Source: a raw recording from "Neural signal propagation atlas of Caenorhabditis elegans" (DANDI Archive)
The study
The authors activate single head neurons of immobilized, awake C. elegans one at a time with light while imaging calcium across the head, to measure how activity passes between neurons and compare this with the anatomical wiring.

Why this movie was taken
It is one short excerpt from one of many recordings made to build up the atlas; it was not chosen for what it shows and may be uneventful. The animal is an L4 larva, wild-type background (AML462), with nuclear GCaMP6s (brighter = more calcium) and the light-activated actuator GUR-3/PRDX-2 throughout its neurons. Left: fluorescence; small spots are neuronal nuclei. Right: change from the first 7 s, orange up, blue down, saturating at ±60%, each frame averaged with the one before. A ring marks the laser's aim from 3 s before each pulse and is red during it: AVAL at 7.7–8.2 s, AFDL at 39.4–39.9 s. 119 frames, 2 per second, 0–58.99 s; no scale. Each frame is a maximum projection of about 25 planes, so depth is lost. Motion and bleaching are uncorrected: movement gives paired orange and blue edges, and a flash only during a pulse can be laser artefact. The view may be rotated or mirrored.

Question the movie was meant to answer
Does calcium change in the targeted neuron or in other head neurons after each pulse, where, when and in which direction?

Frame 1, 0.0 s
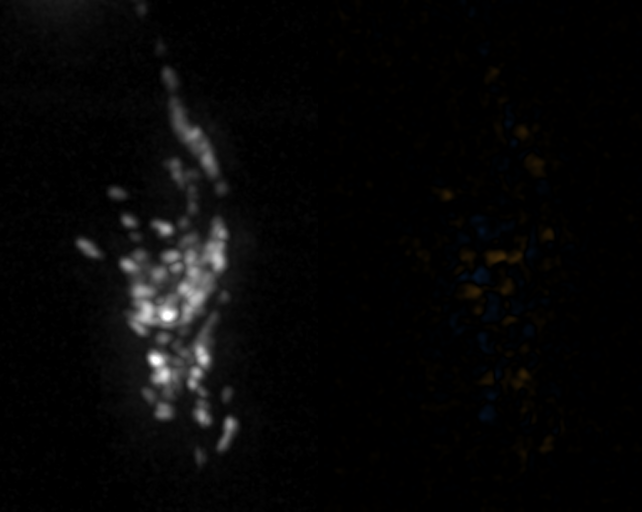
The head nervous system of this L4 worm is awake and near rest, before any stimulus. Its neuron cell bodies crowd into ganglia around the nerve ring, the neuropil where most head synapses form, and each compact spot is a nucleus reporting that cell's calcium through GCaMP6s. Nuclear calcium follows depolarization with some lag, because calcium entering through voltage-gated channels must reach the nucleus. Many worm neurons signal with graded potentials, so slow rises and falls are meaningful.

The experiment will excite one neuron at a time: light drives GUR-3/PRDX-2, which depolarizes the target, and activity may then spread through chemical synapses, gap junctions or released neuropeptides. AVAL, first, is a command interneuron known to promote backward movement and is richly connected, including to its partner AVAR. AFDL, later, is a thermosensory neuron whose main known synaptic partner is AIY.

At present a few nuclei outshine their neighbours, but that could reflect expression level or overlapping cells in the projection as much as calcium. Departures from baseline are weak, scattered and of both signs, often side by side, which fits slight movement and small spontaneous fluctuations better than coordinated activity. No neuron is being targeted yet.

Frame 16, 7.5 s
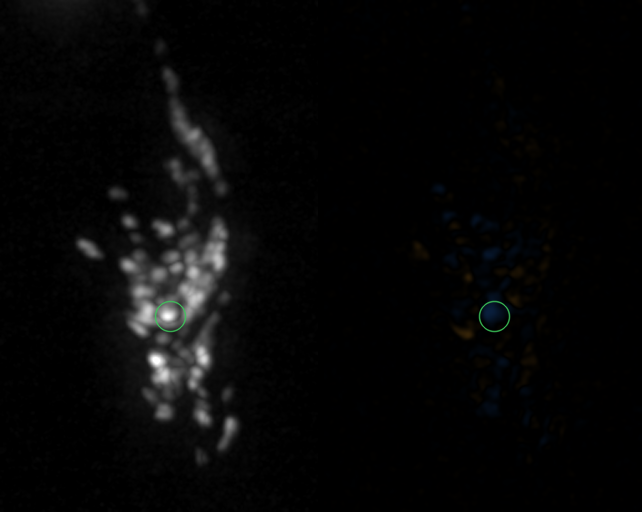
The network has stayed near rest, and AVAL is now targeted but not yet stimulated, so this interval sets the baseline for its response. Many nuclei in the ganglia looked slightly brighter around 1 s, but this faded within a few seconds. So brief and mixed a change fits a small shift of the head through the imaging planes better than a network-wide calcium event, although weak spontaneous activity cannot be excluded.

The aim falls on one of the brightest nuclei, probably AVAL itself, though a cell at another depth could contribute. It has just dipped modestly below baseline, before the pulse, so the actuator cannot be the cause. A neighbouring edge brightens at the same time, suggesting movement, but a small spontaneous fall in AVAL calcium is possible. In other recordings AVA switches between sustained low and high states linked to forward and backward commands; no such switch is evident here.

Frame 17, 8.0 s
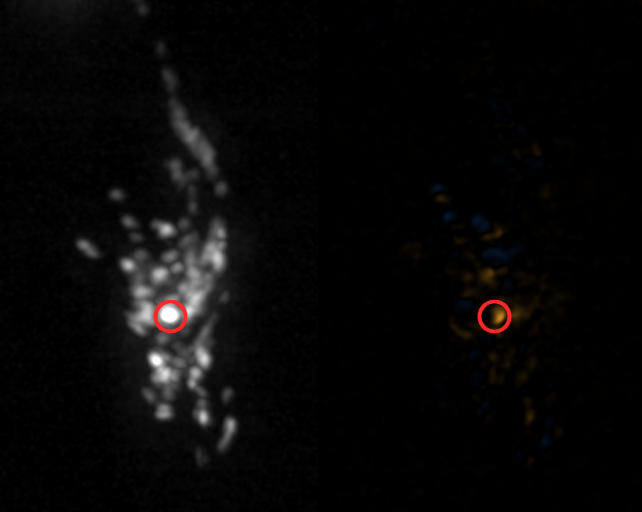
AVAL is now being stimulated, and its nucleus jumps from below baseline to above it within half a second, becoming the brightest in the head. The light should act through GUR-3, a gustatory-receptor relative, with the peroxiredoxin PRDX-2, probably by way of light-generated hydrogen peroxide. The resulting depolarization would open voltage-gated calcium channels, and that calcium would then reach the nucleus.

This could be the start of such a response, but the rise coincides with the pulse, when the laser itself can excite GCaMP6s. Calcium that outlasts the light and decays over seconds would show that AVAL was truly activated.

Two places outside the aim also brighten in this half-second. A patch just beside AVAL goes from slightly below its early level to about a third above it, and a nucleus just anterior to AVAL gains about half its early brightness. Scattered light or very quick spread could explain either, and the anterior nucleus had already flickered by up to about a quarter before the pulse. Other nuclei remain mixed in sign.

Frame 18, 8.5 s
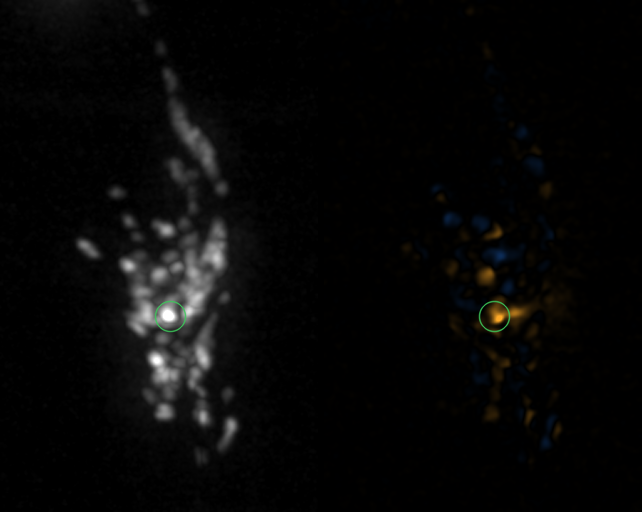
AVAL's nucleus stays bright now that the light is off, although smaller and dimmer than during the pulse. Part of the jump was therefore probably laser-excited fluorescence, while what remains could be calcium that is clearing slowly. The stronger change signal does not show calcium still climbing, because it averages this moment with the pulse. AVAL already reaches the top of the displayed brightness at rest, so only the change signal over the next seconds can reveal a modest lasting rise.

The patch just beside AVAL behaves more like an evoked response. It is still about 40% above its early level in this moment's own fluorescence, with the laser off, so carried-over light cannot explain it. Calcium may have risen in a neighbour through direct light or rapid transmission from AVAL.

The nucleus just anterior to AVAL is dimmer than during the pulse but still about 20% above its early level, so it is a weaker candidate for a downstream response. Other nuclei remain mixed in sign, and no coordinated spread through the head is evident.

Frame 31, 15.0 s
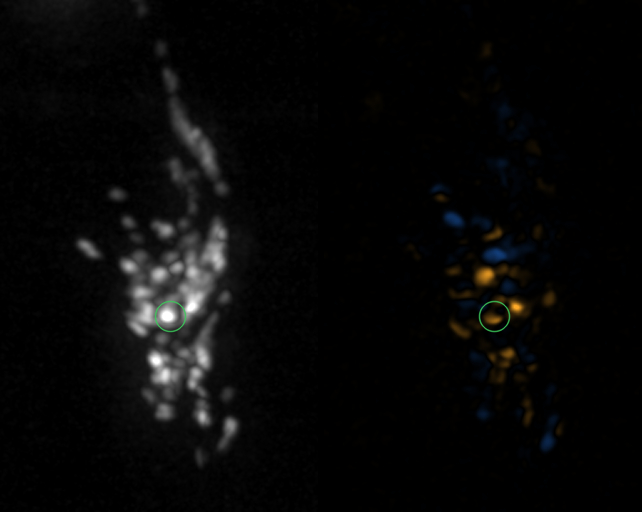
AVAL settles after its flash at a slightly raised level. Most of the jump goes within about a second, so much of it was probably laser-excited fluorescence, but from 9 to 15 s the nucleus still averages roughly 15% above its early level. The rise is lopsided and flickers, so small shifts contribute, yet a modest sustained calcium rise is plausible.

The tissue immediately beside AVAL responds more clearly. The patch that appeared with the pulse never returns to baseline, holding about 20–40% up through 12 s. Within it a compact spot then strengthens and is about 70% up by 15 s, when it is also bright in the fluorescence. The immediate onset fits direct light or fast input, and the later growth fits slower synaptic, peptide or recurrent excitation; one cell or two neighbours could be involved, and their identity is unknown.

The candidate nucleus just anterior to AVAL also averages about 30% above its early level, having been near zero in the seconds before the pulse, though it flickers widely. A more anterior nucleus stays below baseline, but it had begun to dim about four seconds before the pulse, so that fall is not evoked.

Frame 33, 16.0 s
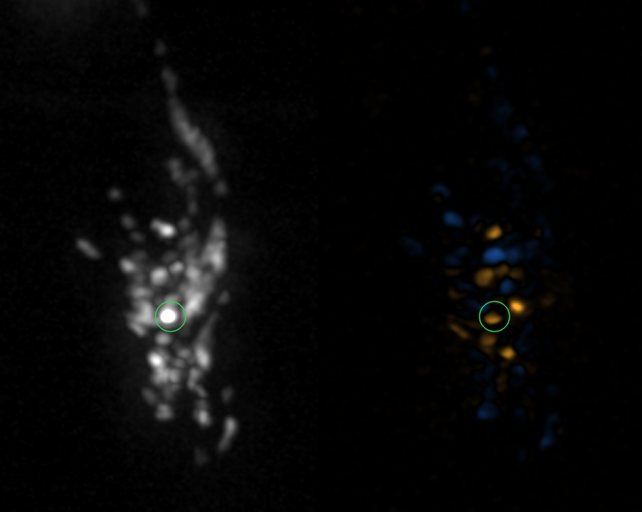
Several nuclei change together in one half-second step at 16 s, about eight seconds after the pulse, which fits a tiny depth shift of the head better than a network event. AVAL brightens with no laser on it, as do the well-anterior nucleus and a small one just posterior to AVAL, while an outlying nucleus and several in the posterior group dim. The well-anterior nucleus has flickered like this all along, before the pulse as well as after it, by about 20–30% either way. A shared burst of calcium is possible, but so abrupt a change in both directions is hard to explain that way. AVAL's rise is still lopsided.

The cell beside AVAL reaches about 70% above its early level at 15–15.5 s and is dimmer in the fluorescence at 16 s; its change signal lags because of frame averaging. One low sample coinciding with the shift does not show that its response is ending.

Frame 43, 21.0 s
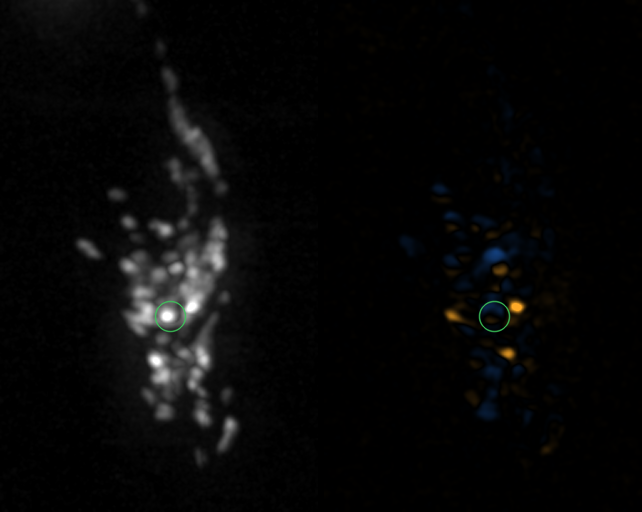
Calcium probably stays raised in the cell beside AVAL. Its signal averages about 60% above its early level from 16 to 21 s and is bright in the fluorescence itself. Because the patch around it first brightened at the pulse, this looks like a prolonged response to AVAL's stimulation, through direct light, synapses or neuropeptides, although spontaneous activity cannot be excluded. A second small nucleus, posterior to AVAL, had begun to rise by about 10 s, peaks near 17 s at almost double its early brightness and stays raised; its slower onset fits delayed input or spontaneous activity.

AVAL flickers, with a one-sided rise that gives way to a dip by 21 s, but averages slightly above its early level, so weak lasting activation remains possible.

The candidate just anterior to AVAL behaves differently. Raised on average since the pulse, it falls from about 20 s and reaches its early level or slightly below by 21 s, so any response there has ended. A separate neighbour of it is now raised. The more anterior nucleus stays below baseline. Across AVAL a spot strengthens from 16.5 s, but its elongated shape and a darker adjoining edge could mean local displacement.

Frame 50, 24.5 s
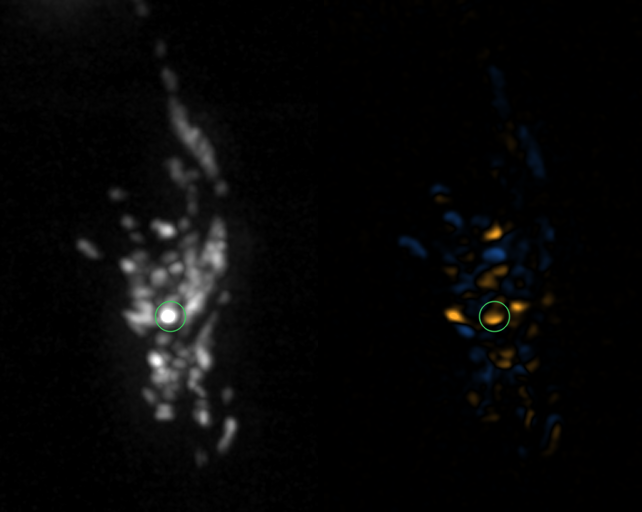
The cell beside AVAL probably still carries raised calcium, with a fast flicker laid over it. It averages about 60% above its early level from 21 to 24 s, dropping briefly in the half-second step at 24.5 s. AVAL and the well-anterior nucleus brighten together near 22 s, fade by 23.5 s and brighten again at 24.5 s, with no laser on, while the cell beside AVAL and the small posterior nucleus weaken. The same opposition appeared at 16 s. Such quick reversals fit small depth shifts, perhaps from muscle or pharyngeal movement, better than calcium, which GCaMP6s usually reports as slower decays. The head barely moves sideways between frames, so the shift would have to be mainly in depth.

The flicker changes brightness for a frame or two at a time, whereas the rise beside AVAL has lasted many seconds, so movement of this kind does not explain it away. The spot across AVAL stays raised in both phases, but a darkened edge beside it still allows displacement. The more anterior nucleus also remains lowered.

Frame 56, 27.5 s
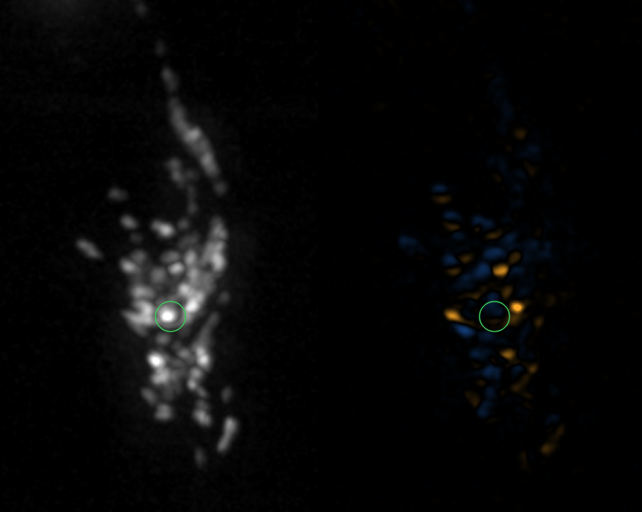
The cell beside AVAL is losing its calcium slowly while the head's fast flicker continues. Averaged over the flicker, its signal falls from about 60% above its early level near 24 s to about 50% by 27.5 s, the gradual course expected of calcium clearing from a nucleus.

AVAL and the well-anterior nucleus fade together by 25.5 s, brighten at 26–26.5 s and fade again by 27.5 s, while the cell beside AVAL and the small posterior nucleus are clearest in the opposite phase. These reversals are too quick and synchronized for separate calcium rises and decays. Small depth shifts from muscle or pharyngeal movement could drive them, and two samples per second could make a faster motion look this slow. A true calcium oscillation is less likely but not excluded.

The raised nucleus anterior to AVAL is not the early candidate but its neighbour. It averages about a third above its early level, whereas the early candidate is now mostly below its own. The neighbour's climb has been gradual, so it is hard to tie to the pulse. The spot across AVAL remains raised.

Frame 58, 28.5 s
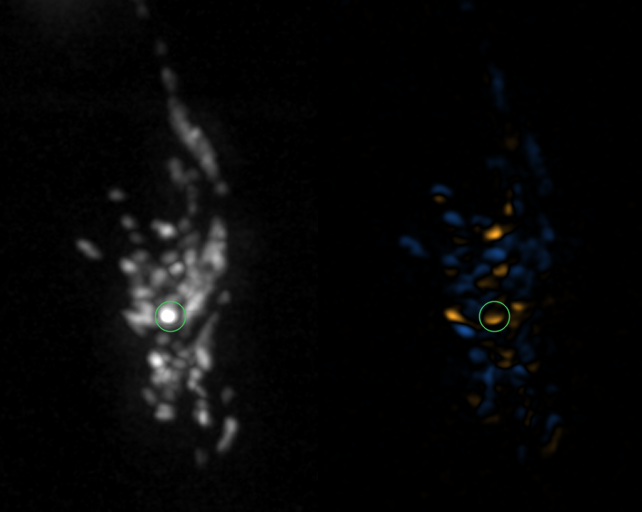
AVAL and the well-anterior nucleus brighten together between 27.5 and 28.5 s with no laser on, so this is probably one more turn of the fast flicker and not a new burst of activity. The cell beside AVAL weakens and the outlying nucleus dips at 28 s, the same grouping as at 16 s. AVAL's rise is again a crescent on one side, as expected from a slightly displaced nucleus. The two-step build-up could partly reflect frame averaging, so it is not good evidence for slowly accumulating calcium.

The cell beside AVAL is also lower than in earlier turns of this phase, about 25% above its early level compared with about 40% at 24.5 s. Its calcium therefore probably keeps declining beneath the flicker, some 20 s after AVAL's pulse.

The neighbour of the early anterior candidate stays raised. The spot across AVAL holds through this swing, but its darkened neighbouring edge remains, so a slow calcium rise there is still only a possibility.

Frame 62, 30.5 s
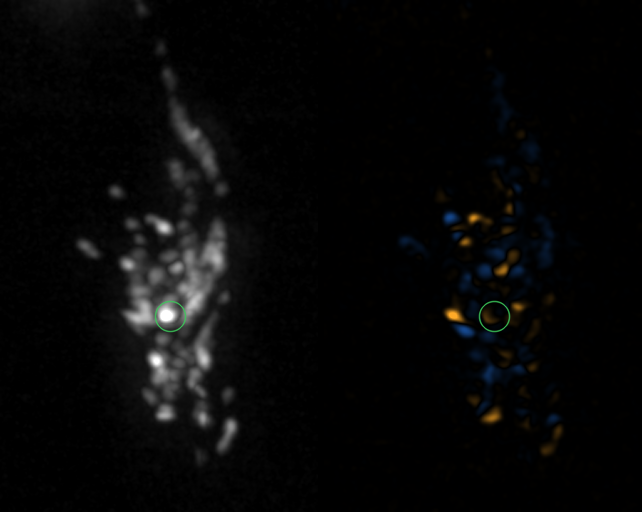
A nucleus in the posterior group begins to brighten while AVAL's surroundings grow quieter. Its signal builds from 29 s and is strongest at 30.5 s, when its fluorescence is about 40% above its early level. That could be a spontaneous calcium rise, but more than 20 s after the pulse it is hard to attribute to AVAL, and a shift in the last half-second may add to it.

From 28.5 to 30 s AVAL keeps its one-sided rise. By 30.5 s that rise has faded to a faint crescent, while a spot right beside the well-anterior nucleus brightens. At the same step, a more anterior nucleus moves slightly toward the nose and loses its paired edges, as expected from displacement.

The cell beside AVAL is bright at 30 s and weaker at 30.5 s, within a slow decline that has continued for several seconds. The spot across AVAL and the neighbour of the early anterior candidate stay raised, without a new onset; the early candidate itself is below its early level.

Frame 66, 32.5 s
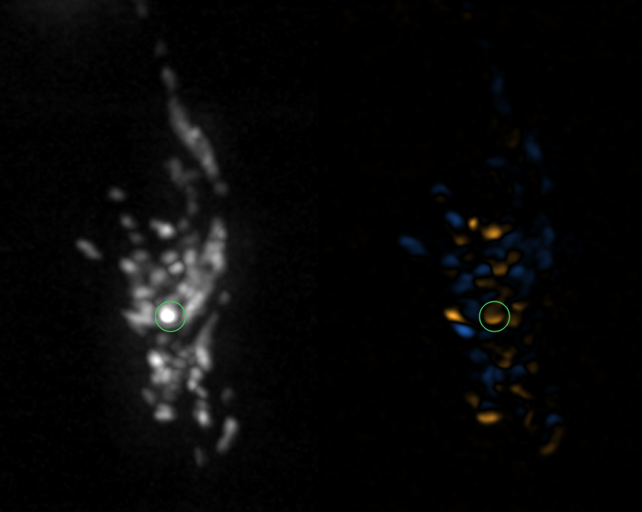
The head nuclei pass through one more full turn of their shared flicker, and no signal appears to spread between them. AVAL falls to or slightly below baseline by 31.5 s, then regains a broad, still one-sided rise by 32.5 s with no laser on. The well-anterior nucleus is brightest at 32 s, when the outlying nucleus falls further below baseline. The cell beside AVAL is clearest at 31–31.5 s and weakens as AVAL recovers. A shared calcium rhythm is possible, but small displacement explains both the timing and the lopsided shapes more simply; several nuclei do shift slightly toward the nose and back here.

The cell beside AVAL now averages only about 25–30% above its early level, less than half of what it held near 20 s, so its slow response is fading.

The posterior nucleus that rose at 30.5 s weakens at 31.5 s and partly recovers as AVAL does, so position probably contributes to its signal too. The neighbour of the early anterior candidate stays raised on average, and the spot across AVAL persists beside its darkened edge; neither shows a new onset.

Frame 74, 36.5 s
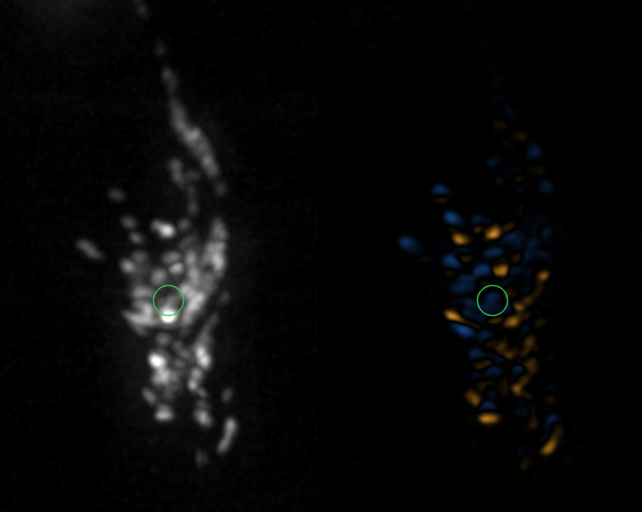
AVAL loses its raised level shortly before the second pulse. It keeps its one-sided rise until about 34 s, drops to or just below its early level by 35 s and stays there through 36.5 s, unlike the brief dips before. Most nuclei nearby change much less, so a real fall in AVAL's calcium is plausible, ending the modest elevation it had held since its pulse; a small depth shift could contribute.

AFDL is now targeted but not yet stimulated. The aim falls just anterior to AVAL, on an area much dimmer than AVAL and mostly somewhat below its early level, as it often has been since about 20 s. Displacement or a small calcium fall could explain that; bleaching is unlikely, because the head as a whole has not dimmed. AFDL's own nucleus is hard to isolate in the projection, and AVAL lies so close that brightening at the pulse will need careful assignment.

The posterior nucleus peaks near 34 s at about 60% above its early level and remains raised. It and the neighbour of the early anterior candidate were already raised, so neither should be credited to AFDL later.

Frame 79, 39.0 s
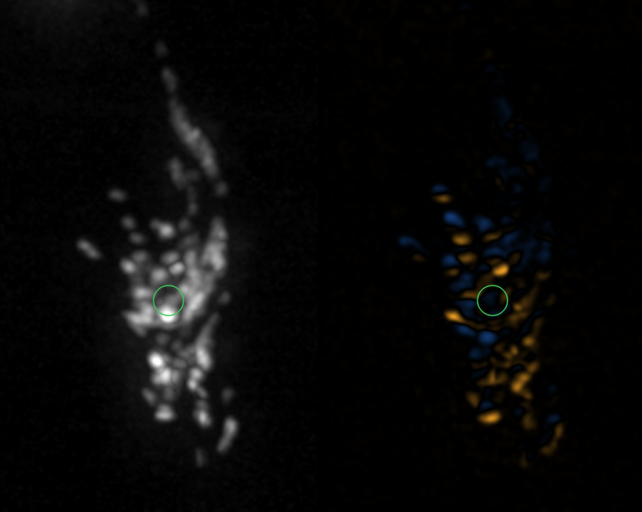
AFDL is still unstimulated, yet the pattern across the head changes just before its pulse, so activity or movement that starts now must not be credited to it later. The targeted area stays slightly below its early level until 38.5 s. By 39 s the dip is shallower and a raised rim has appeared around its anterior side, so a small brightening at the pulse would be hard to interpret. The cluster beside the target, in contrast, holds steadily within about 10% of its early level, a clean baseline.

The head probably moves slightly in the last second. A small nucleus just posterior to AVAL dims in the fluorescence, the well-anterior nucleus loses its rise and the posterior ganglia gain a patchwork of raised spots, nearly together. Spontaneous activity in the posterior group is possible, but the simultaneous opposite changes favour displacement.

AVAL stays near or just below its early level, so its fall has lasted about four seconds. The neighbour of the early anterior candidate, the spot across AVAL and the posterior nucleus remain raised throughout.

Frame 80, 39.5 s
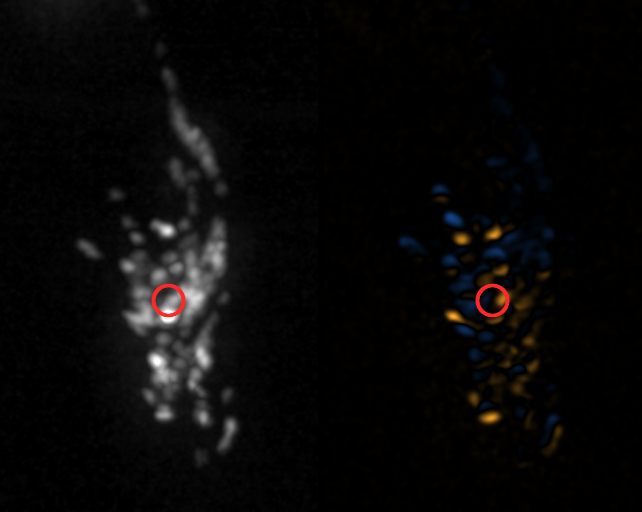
AFDL is now being stimulated, and light acting through GUR-3/PRDX-2 should begin to depolarize it, but a calcium response cannot yet be separated from laser light. A compact rise appears along one side of the targeted area, where the fluorescence jumps by more than half. The other side stays slightly below its early level, so only part of the target area brightens, perhaps AFDL's nucleus or the edge of a neighbour.

The cluster just outside the aim brightens in the same half-second, from about 5% to about 25% above its early level. It was steady beforehand, so this is a second place to watch: scattered laser light would vanish with the pulse, whereas calcium would remain.

The head nuclei also go through their familiar flicker in this step. The well-anterior nucleus brightens sharply, AVAL regains a thin crescent, and the neighbour of the early anterior candidate weakens, the same grouping seen repeatedly without the laser. The posterior patchwork also fades within half a second, which supports displacement there. Spread from AFDL is therefore not needed to explain the well-anterior rise.

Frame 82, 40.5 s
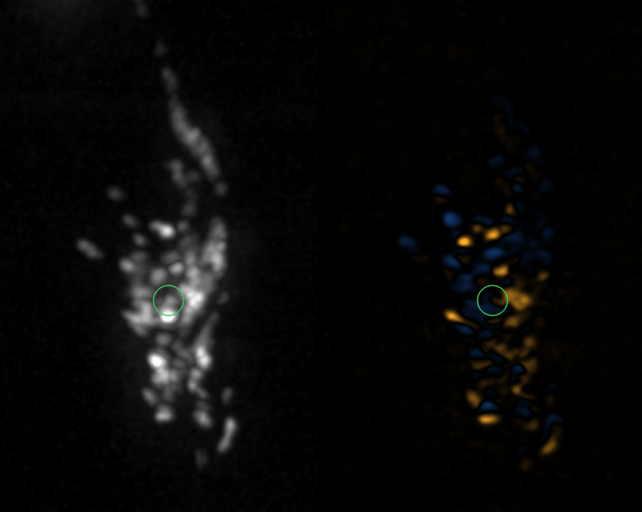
Cells just beside AFDL's aim respond to the pulse, with the clearest time-locked rise seen in this head so far. The cluster goes from about 5% to 40% above its early level between 39 and 40 s and is still there at 40.5 s with the laser off, so carried-over light cannot explain it. The rise is steady from frame to frame, unlike the flicker elsewhere, and the head does not move enough to produce it, so a calcium increase is likely. The projection cannot say whose: light may have reached these cells directly, AFDL may have excited them, or AFDL's own nucleus may lie among them. The patch that responded to AVAL's pulse lay at a similar distance on the same side of that aim, which makes direct light a serious possibility.

The targeted spot itself looks strongest in the change signal at 40 s, when the pulse is averaged in, and is mostly gone by 40.5 s, so much of it was laser light. It nevertheless ends about 10% above its early level, where it had mostly been below before the pulse. The well-anterior nucleus stays raised, and no wider spread is evident.

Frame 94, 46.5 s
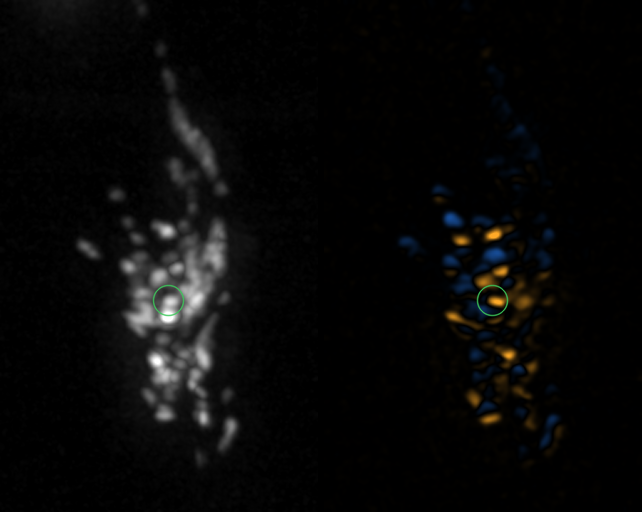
The cluster beside AFDL is slowly losing its calcium rise, while AFDL's target area may be gaining one. The cluster holds about 40–48% above its early level until 43.5 s and falls to about 24% by 46.5 s, a smooth decline that fits calcium clearing after the pulse.

In the target area the raised strip strengthens gradually, from about 10–20% near 42 s to about 40% by 44–46 s, then jumps at 46.5 s to a compact, strong spot that also stands out in the fluorescence. With the laser off for seconds, this cannot be direct laser light. Slow calcium entry after GUR-3 activation, or recurrent input, could cause such a ramp in AFDL or an overlapping cell. The final jump is shared with nuclei just anterior to the target and farther forward, so a small head shift probably adds to it.

The small nucleus posterior to AVAL, which rose after the first pulse, also builds again, from about 35% at 40 s to about 90% at 46 s. It is a candidate for delayed or spontaneous activity.

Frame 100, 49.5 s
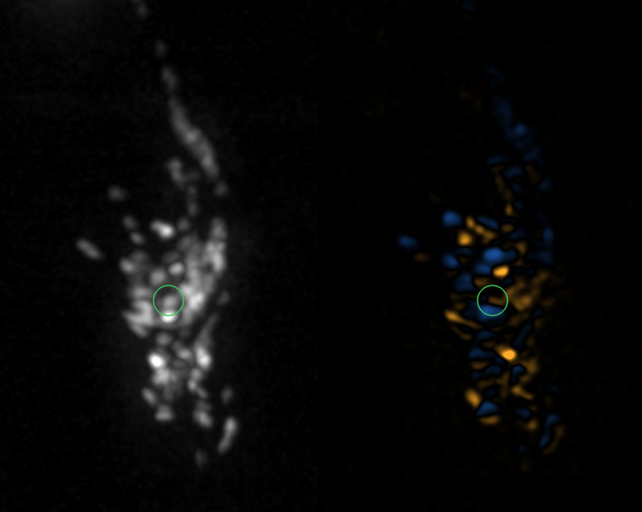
AFDL's target area stays raised on average, with the head's flicker laid over it. The compact signal is strong at 47 s, weaker at 47.5–48 s, strong at 48.5 s and nearly gone in the change signal by 49.5 s, but its fluorescence swings between about 15% and 90% above its early level, never back to the slight dip before the pulse. The well-anterior nucleus is also strong at 48.5 s and breaks into small fragments by 49 s, so movement drives the fast swings. A modest delayed calcium rise in AFDL or an overlapping cell remains plausible beneath them.

The cluster beside the target no longer flashes or falls with those swings. It sits near 25% above its early level, about half its peak, as expected if its calcium is still clearing.

The neighbour of the early anterior candidate and the small nucleus posterior to AVAL strengthen at 49–49.5 s, as AVAL dips. The quick part of that opposition was seen before AFDL was stimulated, so it is not evidence of spread. The small nucleus, however, now averages about 80% above its early level, and that slower climb is not explained by the flicker.

